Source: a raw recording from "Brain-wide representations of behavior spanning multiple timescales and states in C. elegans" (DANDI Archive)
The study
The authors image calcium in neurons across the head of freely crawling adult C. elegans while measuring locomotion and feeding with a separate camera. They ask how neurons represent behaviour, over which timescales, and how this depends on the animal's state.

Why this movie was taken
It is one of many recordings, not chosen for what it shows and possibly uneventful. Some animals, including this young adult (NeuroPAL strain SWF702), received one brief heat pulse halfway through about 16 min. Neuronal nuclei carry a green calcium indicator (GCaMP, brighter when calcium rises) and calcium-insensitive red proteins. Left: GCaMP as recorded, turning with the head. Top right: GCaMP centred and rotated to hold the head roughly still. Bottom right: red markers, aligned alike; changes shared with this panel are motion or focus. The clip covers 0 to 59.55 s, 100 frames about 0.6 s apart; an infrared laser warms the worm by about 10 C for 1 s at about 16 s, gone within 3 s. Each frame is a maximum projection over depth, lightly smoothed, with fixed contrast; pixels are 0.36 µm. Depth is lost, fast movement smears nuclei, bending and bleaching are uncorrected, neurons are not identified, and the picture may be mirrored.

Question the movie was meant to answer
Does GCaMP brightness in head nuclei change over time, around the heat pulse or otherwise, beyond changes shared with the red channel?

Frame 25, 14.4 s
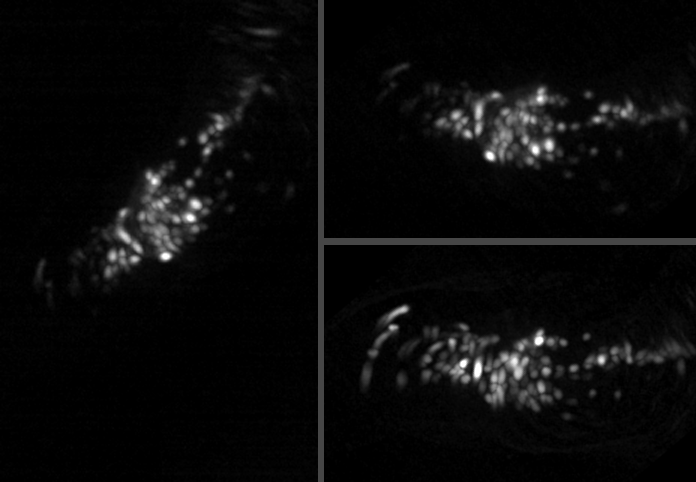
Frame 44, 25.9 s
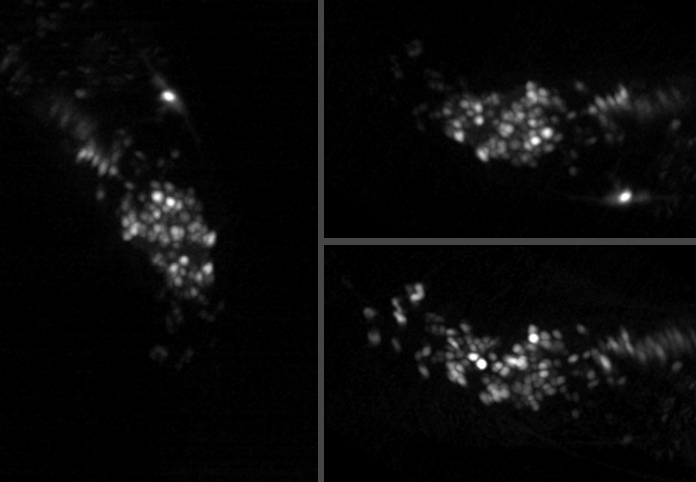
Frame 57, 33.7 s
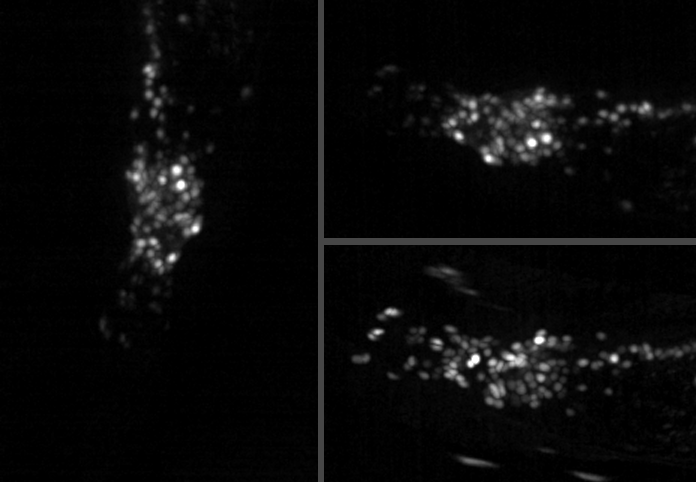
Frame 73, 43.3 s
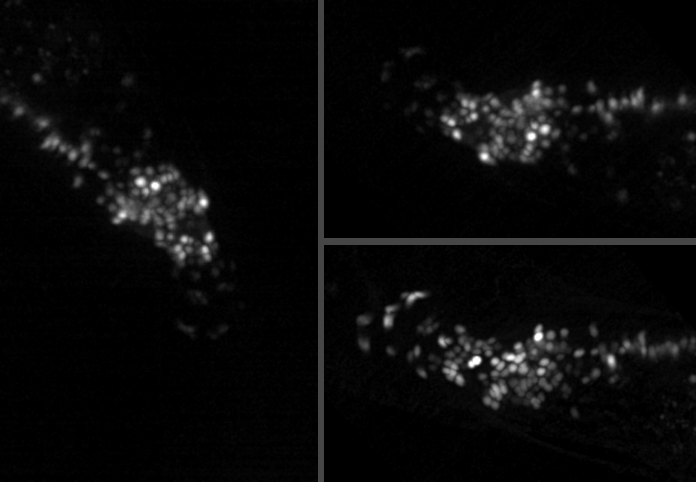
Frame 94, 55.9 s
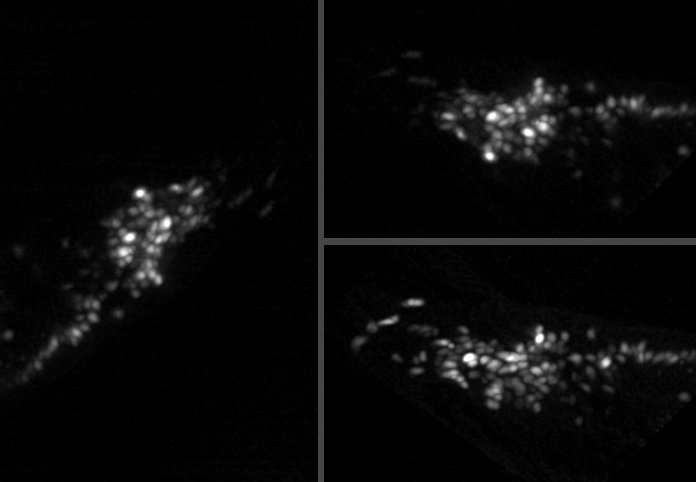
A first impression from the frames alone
The same three nuclei dim and a middle nucleus brightens in both reversals, one after heat and one without a stimulus. Seen: the three brightest nuclei fall in GCaMP around 17.4-19 s and again from 46.3 s to about 50 s. A middle nucleus rises by 18.6 s and is the brightest in the head at 50.5-52.3 s. The red markers show no matching sequence. Known: head interneurons include forward-active (such as AVB, RIB) and reversal-active (such as AVA, AIB, RIM) cells. Inference: heat recruits the ordinary forward/backward switch rather than a separate programme, because the same cells change in the unstimulated reversal. Two events in one worm are few.

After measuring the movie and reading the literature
Three nuclei change alike in two worm reversals
In one crawling worm, two head nuclei lost calcium signal and one gained it, both when the worm backed up just after a heat pulse and when it backed up again about 29 seconds later; this fits the known forward/backward switch, but the cells are not identified.

A worm crawling forward keeps some interneurons active and others quiet; when it backs up, they exchange roles. The first reader saw three bright nuclei dim and a middle nucleus brighten in two reversals, one just after heat and one about 29 s later, and proposed that heat uses the ordinary switch.

The decisive test, depth-resolved traces with NeuroPAL identities over every reversal, could not be run. A test for brain-wide sameness was run and came out against it: the change maps of the two events correlate at 0.46, while forward-crawling comparisons reach 0.54.

What survives is narrower. In 2 of 2 reversals of this one worm, 3 of the 4 named nuclei change as described beyond their red signal. The front of the rear pair falls from 973 to 438 with heat and from 993 to 315 later. The marginal nucleus falls from 987 to 591 and from 832 to 421. The middle nucleus rises from 532 to 824 and from 347 to 847. The rear member of the pair also falls, but by no more than red in the later event (890 to 462; red 424 to 219) and little more with heat.

Several measurements weaken the link to reversing. The marginal nucleus dims near 25 s in forward crawling. The middle nucleus begins the clip high and falls over 15 s of forward crawling, and stays high after the second reversal. The forward-variation range I quote omits these periods. At heat onset, two frames are smeared and both channels drop.

The maximum projection could have produced part of this by overlap or roll, and could explain the rear member completely. Sharp frames with opposite changes argue against it for the other three. Display clipping limits the sizes, and the excerpt holds 100 of 1615 volumes, with one reversal of each kind.

No other movie repeats the comparison, because both other heat animals were already reversing. Reversal-locked dimming is clear in 2 of 4 movies analysed; brightening passes its null in 0 of 4, although groups of both kinds are visible by eye in two.

The likeliest explanation is still the known command switch, at about 0.7 for three nuclei. Cell identity and the route from heat are untested, and the later reversal may be a heat after-effect. The idea is in print: RIM is active in both spontaneous and evoked reversals (PMC8570696), and copper-evoked and spontaneous reversals have been compared brain-wide (PMC13277833). The source paper could not be read. All that is left as new is a timing difference seen once.

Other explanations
1. Projection overlap, roll, focus or smear: about 0.15. A maximum projection can swap which nucleus is seen at a spot, and only a depth-resolved trace would exclude this. It can fully account for B. Against it for the other three: sharp frames 31, 32, 35 and 82-88, opposite-sign changes in one image, and small red changes.

2. Thermal dimming of the fluorophore: about 0.03 as the main cause. It may add to the shared drop at 16.8-17.4 s, but cannot give the middle rise or the second event.

3. Heat-specific activity, or slow activity unrelated to reversing, that happens to match in these cells: about 0.12. The marginal dip near 25 s and the middle nucleus's early decline favour some of this. Two events cannot exclude it.

4. The later reversal is itself an after-effect of heat: about 0.2, compatible with the main explanation. The record says 'Post-stim reversals are not super frequent but long lasting', so it is unprompted but not a clean unstimulated control.

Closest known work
Nearest opened: PMC8570696 (passages). It states from earlier work that AIB, AVA and RIM are active in reversals, that AIY, RIB and AVB are active in forward runs, and that RIM is active in both spontaneous and stimulus-evoked reversals. Same idea; it differs in having identified cells and no infrared heat pulse. What is left as new here is only an unidentified example in one worm with heat as the stimulus, plus a timing difference seen once.

PMC13277833 (passages; 2026 preprint): brain-wide imaging comparing copper-evoked with spontaneous reversals. Same comparison, different stimulus; it reports cells more active in evoked reversals, which warns against 'no separate programme'.

PMC5120884 (passages): RID is low in reversals and rises in forward movement with about 10 s lag to peak. Same direction as the marginal nucleus; no heat, one cell type.

PMC8439659 (passages): in moving whole-brain recordings AVA shows transients at nearly all large reversals, peaking around their end. Similar to the middle nucleus; no heat.

PMC7100941 (passages): heat escape behaviour; the passages read report no such calcium comparison.

Not opened, abstracts only: PMC10770330 (rapid cooling and AIB/RIM/AVA circuits); PMC5142811 (pan-neuronal thermal screen).

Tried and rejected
Tracking with a single reference frame gave false dips and was replaced. The change-map correlation did not exceed its forward-crawling null, so brain-wide sameness was dropped. The reversal-locked map did not pass its null in the main clip (sd 0.19 against null maximum 0.25; tails -0.49 and 0.44 against -0.52 and 0.61), where reversals fill 14% of frames. In the case visible by eye, rec_16049378, it passed for spread (0.43 against 0.41) and dimming, but not for brightening (0.72 against 0.79). B was dropped from the claim after comparing its GCaMP fall with its red fall. Cell identities are guesses.

